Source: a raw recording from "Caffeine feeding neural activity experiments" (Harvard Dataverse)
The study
Five starved, tethered female Drosophila were imaged in 4-min trials before, during and after drinking sucrose alone (one fly) or sucrose with 8 mg/ml (one) or 40 mg/ml caffeine (three), to compare neural activity and behaviour. Controls are pre-feeding trials and the sucrose-only fly; trials of one fly are repeated measures.

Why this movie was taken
It is a post-feeding trial of the only low-dose fly (8 mg/ml caffeine + 8 mg/ml sucrose), starting 29.9 min after the start of the feeding trial; the fly is on an air-supported ball. Top left: two-photon cross-section of the cervical connective (axons between brain and nerve cord), pan-neuronal GCaMP6f green (calcium), tdTomato magenta (anatomy), not motion-corrected; dorsal up (inferred), 0.48 µm/px across, about 0.5 vertically (inferred). Top right: GCaMP dF/F, motion-corrected, background masked: black 0 or less, blue 40%, red 100%, orange 200%, yellow 300%, white 400% or more; F0 comes from this trial's dim frames. Residual motion can mimic signal, mainly at edges. Bottom: synchronised side camera, head right, scale unknown, time-averaged, so steps are unresolved and moving legs or ball blur. 243 frames, 0.986 s each, covering 0-239.5 s; each averages 16 scans.

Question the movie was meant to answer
About 30 min after low-dose caffeine feeding, does calcium in the connective change over the trial, where and when, and how does it relate to the fly's behaviour?

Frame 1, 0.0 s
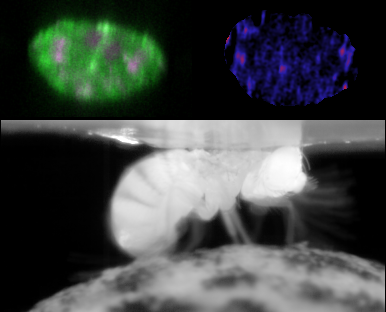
The cervical connective is the fly's main neural link between brain and body: descending axons carry commands to the motor circuits of the nerve cord, and ascending axons return information about limb movement and state. Cut across, hundreds of axons fill the oval. GCaMP6f brightens as calcium rises in them, largely through spiking, while tdTomato marks anatomy. The two dim, round profiles flanking the dorsal midline are probably the giant fibres, large escape-command axons.

Caffeine can block adenosine receptors, inhibit phosphodiesterase and, at high concentrations, release stored calcium through ryanodine receptors; in flies its wake-promoting effect does not need the one known adenosine receptor and depends on dopamine (PMC4751479). The trial asks whether a low dose, half an hour on, alters traffic here beyond what behaviour explains; in this study, high-dose feeding was reported to produce large waves of activity.

The connective is not at rest as the trial opens. Weak signal, mostly below 40% dF/F, fills most of the section, which averages about 15%, with small foci near 70-100% on both lateral flanks and one near the centre; those at the rim could be residual motion. The fly is mildly active without clearly walking: its forelegs blur into a fan ahead of the head, suggesting rubbing or waving, while the mid legs hold a stance and the ball's pattern is softened but readable. The large, downcurved abdomen probably still holds the meal.

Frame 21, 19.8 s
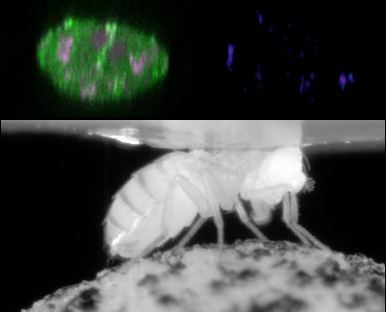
Traffic in the connective rises when the fly is active and falls to a low floor when it stands still. The strongest rise comes first, at 1.0 s, as the abdomen uncurls and the forelegs wave: the section averages about 22% dF/F, and two ventral foci, one on each side of the midline, exceed 100%. They fade by 2.0 s and are largely gone by 3.0 s. The ball is only softly blurred, so traffic need not scale with ball movement. In other work, descending neurons active in head grooming run ventrally, with a prominent medial-ventral pair (PMC9605690); these axons might be similar, but the view cannot show whether the legs touch the head.

At 12.9 s the legs and ball smear together, as in walking or struggling, and patches above 40% cover about an eighth of the section, with foci near 100% ventrolaterally and 90% near the centre and on the flanks. Foreleg-only movement at 3.0 and 9.9 s comes with weaker signal. By 16.8 s the fly is standing almost still; apart from a dorsal rim focus, which could be motion, the axons are quiet, and by 19.8 s nearly all are at or below F0.

The broad rise probably combines descending drive with ascending limb feedback, though motion may sharpen the rim. Nothing yet requires a separate caffeine effect. What looks like the proboscis hangs partly extended at 19.8 s.

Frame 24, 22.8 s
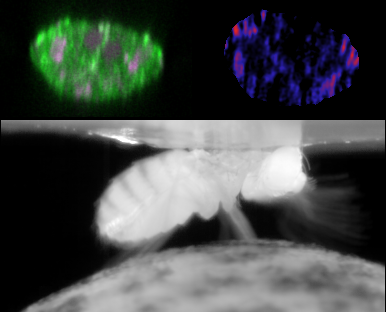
The fly breaks its stillness, and connective traffic climbs off the floor with it. At 20.8 s the limbs are just starting to blur, while nearly all axons are still at or below F0. By 21.8 s the forelegs sweep ahead of the head, the ball is moving and the abdomen has lifted; patches near 40% dF/F appear, and by 22.8 s they are denser, with foci at 100% or more on both flanks and one dorsolateral shoulder. The hanging proboscis has been withdrawn.

This second onset strengthens the link to movement. Movement probably began late in the 20.8 s average, so one-second frames cannot separate commands from limb feedback; both are likely. The connective also shifts as the fly moves, making the rim foci least secure, but the scattered interior rise is harder to explain that way. The presumed giant-fibre region stays largely dark, giving no sign of strong escape drive, though a single spike might be missed.

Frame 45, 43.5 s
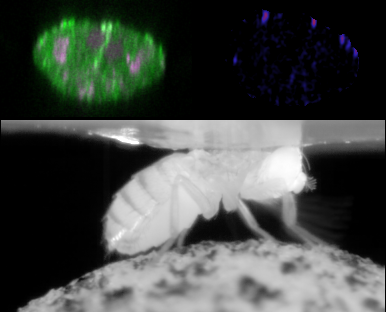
The fly alternates between whole-body bouts and pauses every few seconds, and broad connective traffic follows. When all the legs and the ball blur, at 29.7, 33.6 and 39.6 s, weak signal spreads across the section, which averages 10-13% dF/F with scattered patches near 40%. When the ball's pattern sharpens, at 25.7, 36.6 and 43.5 s, the interior dims. At 36.6 s the forelegs still sweep in the air, yet nearly all axons sit at or below F0, so foreleg movement alone does not drive the broad rise. Recruitment of the other legs probably adds both descending drive and sensory feedback.

A focus just ventral to the presumed giant fibres approaches 100% at 29.7 and 39.6 s, and is weaker, near 60%, at 33.6 s. Its interior position and return with bouts suggest movement-linked axons, though shifts in the imaging plane could contribute. A foreleg is folded beneath the head in both of the stronger frames. At 43.5 s small dorsal and lateral rim foci outlast the interior signal; these may be rest-active axons or residual motion. The peaks do not grow from bout to bout, so there is still no sign of a separate caffeine-driven wave.

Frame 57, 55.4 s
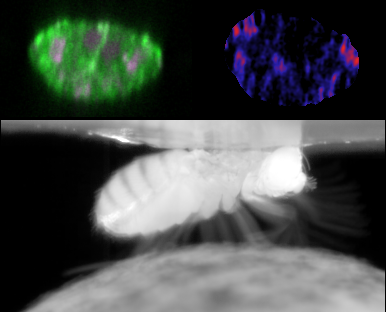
Two more whole-body bouts separated by a pause carry connective traffic up, down and up again, and the axons do not all follow the same course. As the legs and ball blur and the abdomen lifts at 45.5 s, the focus ventral to the presumed giant fibres reaches about 100% and brightens in the raw GCaMP image too. By 47.5 s it has faded while the flanks are active. It returns at 53.4 s, then weakens at 55.4 s as patches near 100% spread across both flanks. These central axons may favour bout onset or a particular movement such as raising the abdomen, but two sampled bouts cannot decide.

At 49.5 s, with the ball readable again, ventral and lateral signal lingers, perhaps from leg adjustment or slowly clearing calcium. By 51.5 s the interior is near its floor although the forelegs still sweep, again showing that foreleg movement alone is not enough. The broader flank signal at 55.4 s accompanies vigorous movement and a shifted connective, so it needs no separate caffeine wave.

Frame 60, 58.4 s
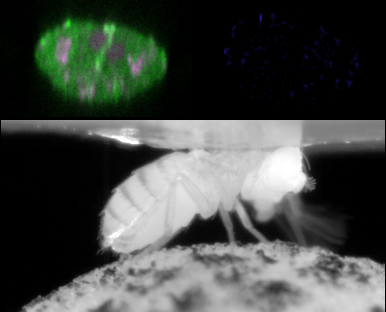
The fly drops out of its bout, and connective traffic drains back to the trial's floor within about three seconds. By 56.4 s the mid and hind legs are planted and the ball is nearly still, and most interior axons have already dimmed. Firing has probably fallen sharply, with the remainder reflecting small postural adjustments and calcium still clearing. The flank foci last longest, but they lie at the rim while the connective is shifting back. The central focus lingers near 40% at 56.4 s with the abdomen still partly raised, then fades as it sinks toward the ball. That weakens my bout-onset idea and fits abdominal posture slightly better, though slow calcium clearance would look the same.

At 58.4 s the forelegs still sweep and the proboscis is extending, perhaps during grooming, yet nearly all axons sit at or below F0. Proboscis motor neurons lie in the brain, and local nerve-cord circuits can pattern foreleg rhythms, so these movements may need only sparse connective traffic.

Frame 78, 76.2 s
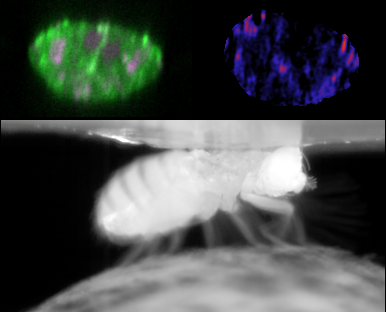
The central axons follow one whole-body movement state more closely than locomotion in general. The focus ventral to the presumed giant fibres returns to about 100% at 61.4, 67.3 and 76.2 s, each time with the abdomen raised. It is absent at 64.3 and 73.2 s, when legs and ball move but the abdomen stays low. This strengthens the abdominal-posture idea over bout onset. However, in the same three frames a foreleg reaches down toward the ball, so the axons could instead carry foreleg feedback or a command shared by both, and posture-linked shifts of the connective remain a confound.

At 70.3 s the fly pauses and interior traffic falls, leaving mainly rim foci. At 73.2 s most axons stay near F0 despite the blurred ball, so my earlier view that recruiting the other legs suffices was too simple. Movement may have begun late in that average, before calcium built up, or been gentler. Broad traffic returns by 76.2 s at its usual size, with no sign of a separate caffeine wave.

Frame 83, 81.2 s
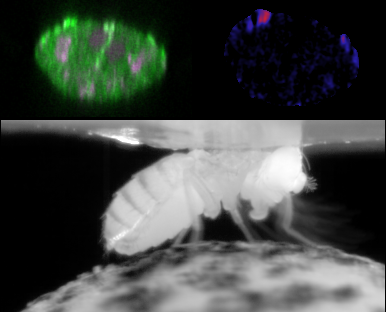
The fly winds down its bout, and the central axons fall quiet before the rest of the connective. Their focus ventral to the presumed giant fibres stays near 80% at 78.2 s, then has mostly faded by 79.2 s, while both flanks and the ventral region still carry signal. The abdomen is lower by then but still partly raised, so posture alone does not set this activity. At 81.2 s a foreleg is planted on the ball without bringing the focus back, so foreleg contact is not sufficient either. A command for, or feedback from, one vigorous phase of movement fits better, though an imaging-plane shift remains possible.

By 80.2 s the ball is nearly still, yet the section still averages about 14% dF/F, now mainly at the dorsal rim and one flank, where foci exceed 120%. Calcium may be clearing slowly, or the connective may be shifting as the fly settles. By 81.2 s most interior axons are near F0. A dorsal rim focus outlasts them, as at 16.8 s, either rest-active axons or residual motion. The proboscis extends again just after movement stops, as at 58.4 s, with no broad calcium rise and no sign of a caffeine wave.

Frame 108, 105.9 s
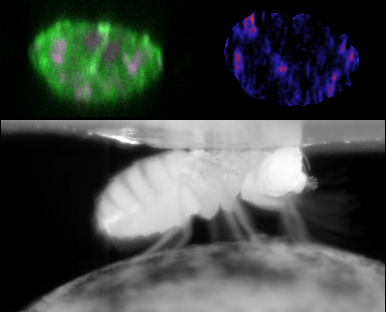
The fly keeps switching between stillness and movement, and the central axons become active as a bout begins. With the legs planted at 85.1 and 93.0 s, nearly all axons fall to the trial's floor, even with a foreleg sweeping at 93.0 s. A mild bout at 89.1 s brings only sparse signal. In the next large bout the focus ventral to the presumed giant fibres climbs to about 65% at 96.0 s and 94% at 97.0 s, with the abdomen high, while the section still averages 7-12% dF/F. At 98.0 s the abdomen sinks, the ball blurs more and the section reaches 19%, with stronger flank and dorsal-rim foci, but the central focus has fallen to about 60%. Vigour alone therefore does not set it. By 105.9 s the ball moves less, the abdomen is up again and the focus is back near 75%.

An abdominal or early-bout command, or its feedback, fits better than the vigorous phase I proposed at 81.2 s, though imaging-plane shifts could follow posture too.

At 101.9 s the forelegs rise before the head, perhaps grooming the antennae, while flank and ventral signal lingers without the central focus. Ventral axons would suit head grooming, whose descending neurons run ventrally in other flies (PMC9605690). Peaks remain their usual size, with no separate caffeine wave.

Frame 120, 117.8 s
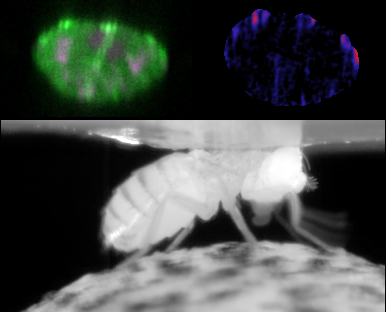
The fly sustains one long whole-body bout with a brief lull and then stops, with the central axons again following its abdomen. The focus ventral to the presumed giant fibres is near 80% at 107.9 s, almost disappears at 109.9 s as the abdomen dips with the legs still moving, and returns to 80% by 111.8 s as it lifts. At 113.8 s the ball is smeared almost featureless, as at 98.0 s, yet the abdomen is high and the focus passes 100%. It eases to about 75% at 115.8 s and recovers to about 90% at 116.8 s with the abdomen still up. Posture or its command therefore predicts these axons better than vigour, although a foreleg is also folded beneath the head in the three later frames and could share the command.

By 117.8 s the legs are planted and the proboscis is out, and the central focus has gone, but the interior still averages about 5% dF/F, above the level of full stillness, so calcium may still be clearing. Dorsal and lateral rim foci remain, and the dorsal ones also look brighter in raw GCaMP. Axons active at rest or with proboscis extension could explain this, as could a posture-linked plane shift. Again, no caffeine wave appears.

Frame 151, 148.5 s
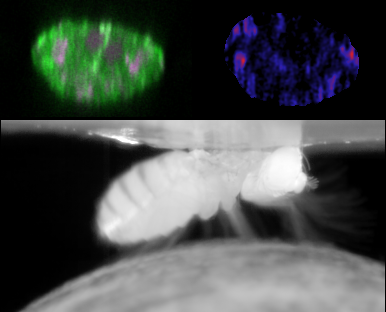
The fly keeps switching between whole-body bouts and pauses, and the central axons follow abdominal posture only in part. At 122.7 s the legs and ball blur with the abdomen low, and traffic spreads without a central focus. Two seconds later the abdomen lifts, a foreleg is folded beneath the head, and the focus ventral to the presumed giant fibres passes 120%. It is near 100% again at 138.6 s, with the abdomen up. After the next pause it jumps to nearly 120% at 145.5 s, while the section averages only about 8% dF/F, then drops by 147.5 s. At 148.5 s the abdomen is about as high as at 138.6 s and broad traffic has reached 14%, yet the focus is only near 45%. Posture alone was therefore too strong an account. As at 97.0 s, these axons led the broad rise, so they may carry a brief early command or phasic feedback, though the 124.7 s peak came mid-bout.

At 127.7 and 143.5 s the fly stands nearly still with its proboscis out, and interior axons sit near the floor. Dorsal rim signal is near 90% at 127.7 s; it exceeds 100% at 141.5 s as the fly stops, and has halved by 143.5 s with the proboscis still out, so extension alone does not sustain it. Bout peaks have not grown, and stillness still returns the connective to its floor, leaving no sign of a caffeine wave.

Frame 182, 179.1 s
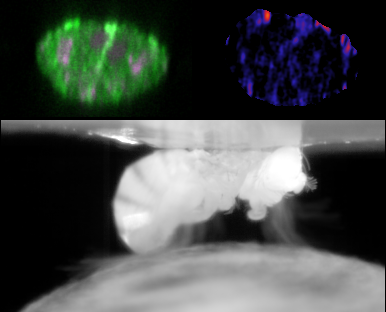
The central axons hold a sustained discharge while the fly steps with its abdomen mostly curled down. Between 163.3 and 171.2 s the focus ventral to the presumed giant fibres stays strong, reaching about 95-115%, for some eight seconds, its longest run so far, while the section averages only 7-14% dF/F. The abdomen is sharply outlined in some of these frames and blurred in others, and curled down in most, so neither raised posture nor abdominal movement is required. A foreleg is folded or reaching down beneath the head through most of this run, and at 158.3 s, when the abdomen swings strongly and the focus is as bright. The focus is about half as strong at 148.5 and 153.4 s, with the forelegs fanned ahead, and largely gone at 174.2 and 179.1 s as the proboscis extends. Foreleg stepping or its command now fits better than the abdomen, though tissue shift could contribute. So long a run also means these axons are not confined to the start of a bout.

At 153.4 s the ball's pattern is readable, yet the section still averages about 12%, probably calcium clearing or postural effort. By 179.1 s dorsal rim foci reach about 150% and look brighter in raw GCaMP, with the proboscis out and the ball moving. The connective has also shifted, so activity there is uncertain; the interior stays modest, with no caffeine wave.

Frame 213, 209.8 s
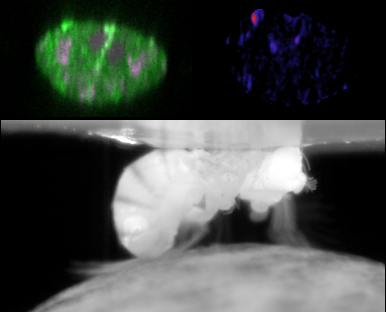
The central axons keep company with a lowered foreleg, and broad traffic parts from ball movement. The focus ventral to the presumed giant fibres is near 85% at 184.1 s with the abdomen low and sharply outlined, and again at 189.0 s as it lifts and blurs. It is near 95% at 194.0 s with the ball almost still, but is absent at 204.9 s although the abdomen blurs. A foreleg is folded or reaching down in all three frames with the focus, yet forelegs also reach the ball at 204.9 and 209.8 s without it, so foreleg movement or a shared command is only a partial fit. At 193.0-194.0 s a dorsolateral rim focus passes 200%, the strongest signal so far, but it lies where residual motion is most likely.

From 199.9 to 209.8 s the ball and legs blur while the section mostly averages only 3-7% dF/F, so gentle stepping or leg rubbing may need only sparse traffic. A brief rise to about 9% interrupts this at 205.9 s, when the dorsal rim passes 180% and the central focus reaches about 55%. At 209.8 s, with the proboscis out, two small foci near 50% or more appear near the dorsal midline, perhaps a different axon group, beside the recurrent, motion-prone dorsal rim focus. No caffeine wave emerges.

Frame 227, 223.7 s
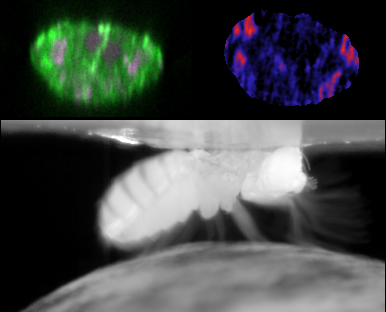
The fly stops briefly and then starts a new bout, in which the central axons lead and the flanks follow. The ball and legs are still moving at 214.8 and 216.7 s, yet traffic stays sparse, then weak and diffuse, so gentle movement again needs little of it. By 218.7 s the legs are planted, and the interior sits at its floor although a foreleg still sweeps.

At 221.7 s the abdomen lifts and the focus ventral to the presumed giant fibres reaches about 80%, while the section averages only 6% dF/F. By 223.7 s the section averages about 21%, close to the trial's first peak at 1.0 s, and flank foci pass 100% and also brighten in raw GCaMP. The central focus has by then eased only modestly, to about 65%, with the abdomen still raised. A similar order appeared at 45.5-47.5, 53.4-55.4, 97.0-98.0 and 145.5-148.5 s, so these axons often, but not always, favour early bout phases. The focus also appears almost alone at 211.8 s, with the abdomen low. A foreleg is folded beneath the head both times, supporting the foreleg idea, though the abdomen's outline also blurs. The flank rise stays movement-linked and motion-prone, with no caffeine wave.

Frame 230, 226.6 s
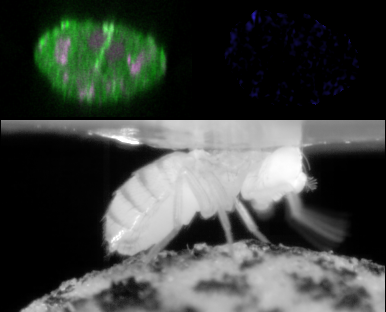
The fly ends its bout, and connective traffic collapses to the trial's floor within three seconds. At 224.7 s the legs slow and the ball's pattern is reappearing; the interior and most flank foci weaken, while the foci on one dorsolateral shoulder hold or strengthen slightly. By 225.6 s the mid and hind legs are planted and the abdomen has lowered. The focus ventral to the presumed giant fibres has gone, leaving mainly small rim foci. Those rim axons may clear calcium more slowly or stay active longer, but the connective shifts back as the abdomen drops, so motion may contribute.

By 226.6 s nearly all axons are at or below F0, although a foreleg still sweeps and the proboscis is starting to extend. The dorsal rim focus is only faint, again weakening a link to proboscis extension. Such complete shutdown argues against self-sustaining caffeine-driven activity, although this trial's own F0 would hide a uniformly raised baseline.

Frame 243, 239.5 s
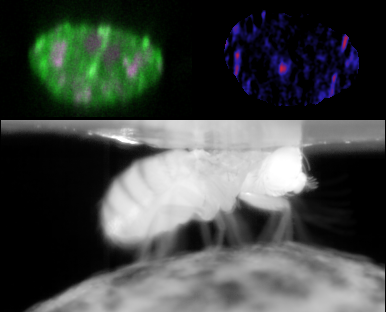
The fly ends the trial as it began, alternating between movement and pauses, with connective traffic rising and falling to match. At 228.6, 235.5 and 239.5 s the legs and ball blur, and patches near 40% dF/F spread, with flank foci near 70-90%. Between 230.6 and 232.6 s the legs are planted and the section averages about 1%, at first with a foreleg still sweeping, then with every leg still and the proboscis out. It is near that floor again at 237.5 s. Gentler stepping or shifting at 233.6 s brings little signal.

The focus ventral to the presumed giant fibres nears 100% at 228.6, 234.6 and 239.5 s, and is bright in raw GCaMP at 239.5 s. Each time the abdomen's outline is blurred and a foreleg is folded beneath the head. At 234.6 s it leads again: the section then averages 7%, and one second later, when the forelegs fan out ahead, broad traffic is near 12% and the focus has fallen to about 60%. A shared motor command or its feedback fits best, with tissue shift still possible.

Peaks have not grown over four minutes, the largest broad rise being at 1.0 s, and no caffeine-like wave appeared. A subtler or uniform effect would need comparison with the pre-feeding and sucrose trials.

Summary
The cervical connective carries descending commands from the brain and ascending reports from the body, and here its traffic mostly followed whole-body movement. During bouts (12.9, 55.4, 98.0, 223.7 s) the section averaged about 15-21% dF/F, with scattered patches above 40% and flank foci near or above 100%. When the fly planted its legs (19.8, 58.4, 93.0, 226.6 s), it fell to about 1-3% within a few seconds, even if a foreleg kept sweeping. The largest broad rise (22%) came at 1.0 s with the ball only softly blurred, when a pair of ventral foci lit up for a second or two. Gentle leg and ball movement (73.2, 199.9-204.9 s) needed little broad traffic.

One small group of axons, ventral to the presumed giant fibres, kept its own schedule. It neared or passed 100% in many bouts (61.4, 113.8, 239.5 s), often a second or more before the broad rise peaked (97.0, 145.5, 234.6 s), was weak in others (64.3, 122.7 s), and stayed high for about eight seconds at 163.3-171.2 s. Dorsal and dorsolateral rim foci peaked above 200% at 193.0 s, where motion is hardest to exclude. The presumed giant fibres stayed largely dark.

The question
Partly answered. Connective calcium changes repeatedly over seconds, mainly on the flanks, at the dorsal rim and in the central focus, and its broad rises accompany movement, averaging about 12% in the quarter of frames with the blurriest ball and 4% in the quarter with the sharpest. I saw no progressive growth and no large wave independent of behaviour in any frame. From pauses to bouts, whole-section GCaMP rose about 21% while tdTomato rose 3%, so motion is unlikely to explain most of the broad rise.

Other flies give a scale. The sucrose fly at about 31 min showed similar movement-linked rises, up to about 34%. A high-caffeine fly at about 36 min stood still while a wave held the section above a 100% average for about 25 s, peaking near 275%. Nothing like that happened here.

The movie cannot say whether the low dose had a subtler effect. It shows one fly at one dose, F0 comes from the same trial, and rim signal is motion-prone. This fly's own pre-feeding trials are needed.

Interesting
1. The central axons may carry a command or feedback for one component of a bout. A folded foreleg and a raised or moving abdomen often accompany them, but each has exceptions. With the focus strong rather than quiet, raw GCaMP there is about 76% higher and tdTomato only 8%, so the signal is probably mostly calcium. Recurrence: confident; early lead: moderate; function: low confidence. Test by regressing the signal on tracked joints at higher speed, then label and silence candidate neurons.

2. Foreleg sweeping continued with the connective near its floor (36.6, 58.4, 226.6 s). In other work, the brain brightened globally in walking but not in grooming (PMC6395010), and most recorded descending neurons encoded walking, few head grooming (PMC9605690). Nerve-cord circuits may sustain this rhythm with sparse descending input. Moderate confidence in the dissociation, low in the mechanism, since few active axons or slow averaging could hide drive. Test with faster imaging and by silencing descending grooming neurons mid-sweep.

3. The proboscis often extended as movement stopped (58.4, 81.2, 117.8, 226.6 s), and was seen out in about 43% of still frames and 18% of moving ones, though folded forelegs may hide it and it also stayed out for about ten seconds of movement around 179.1 s. In other work, resting flies often extend the proboscis, and some ascending neurons track the number of extensions (PMC10076225); here it could also reflect the meal or grooming. Low to moderate confidence. Test by scoring extensions against pauses before and after water, sucrose or caffeine.

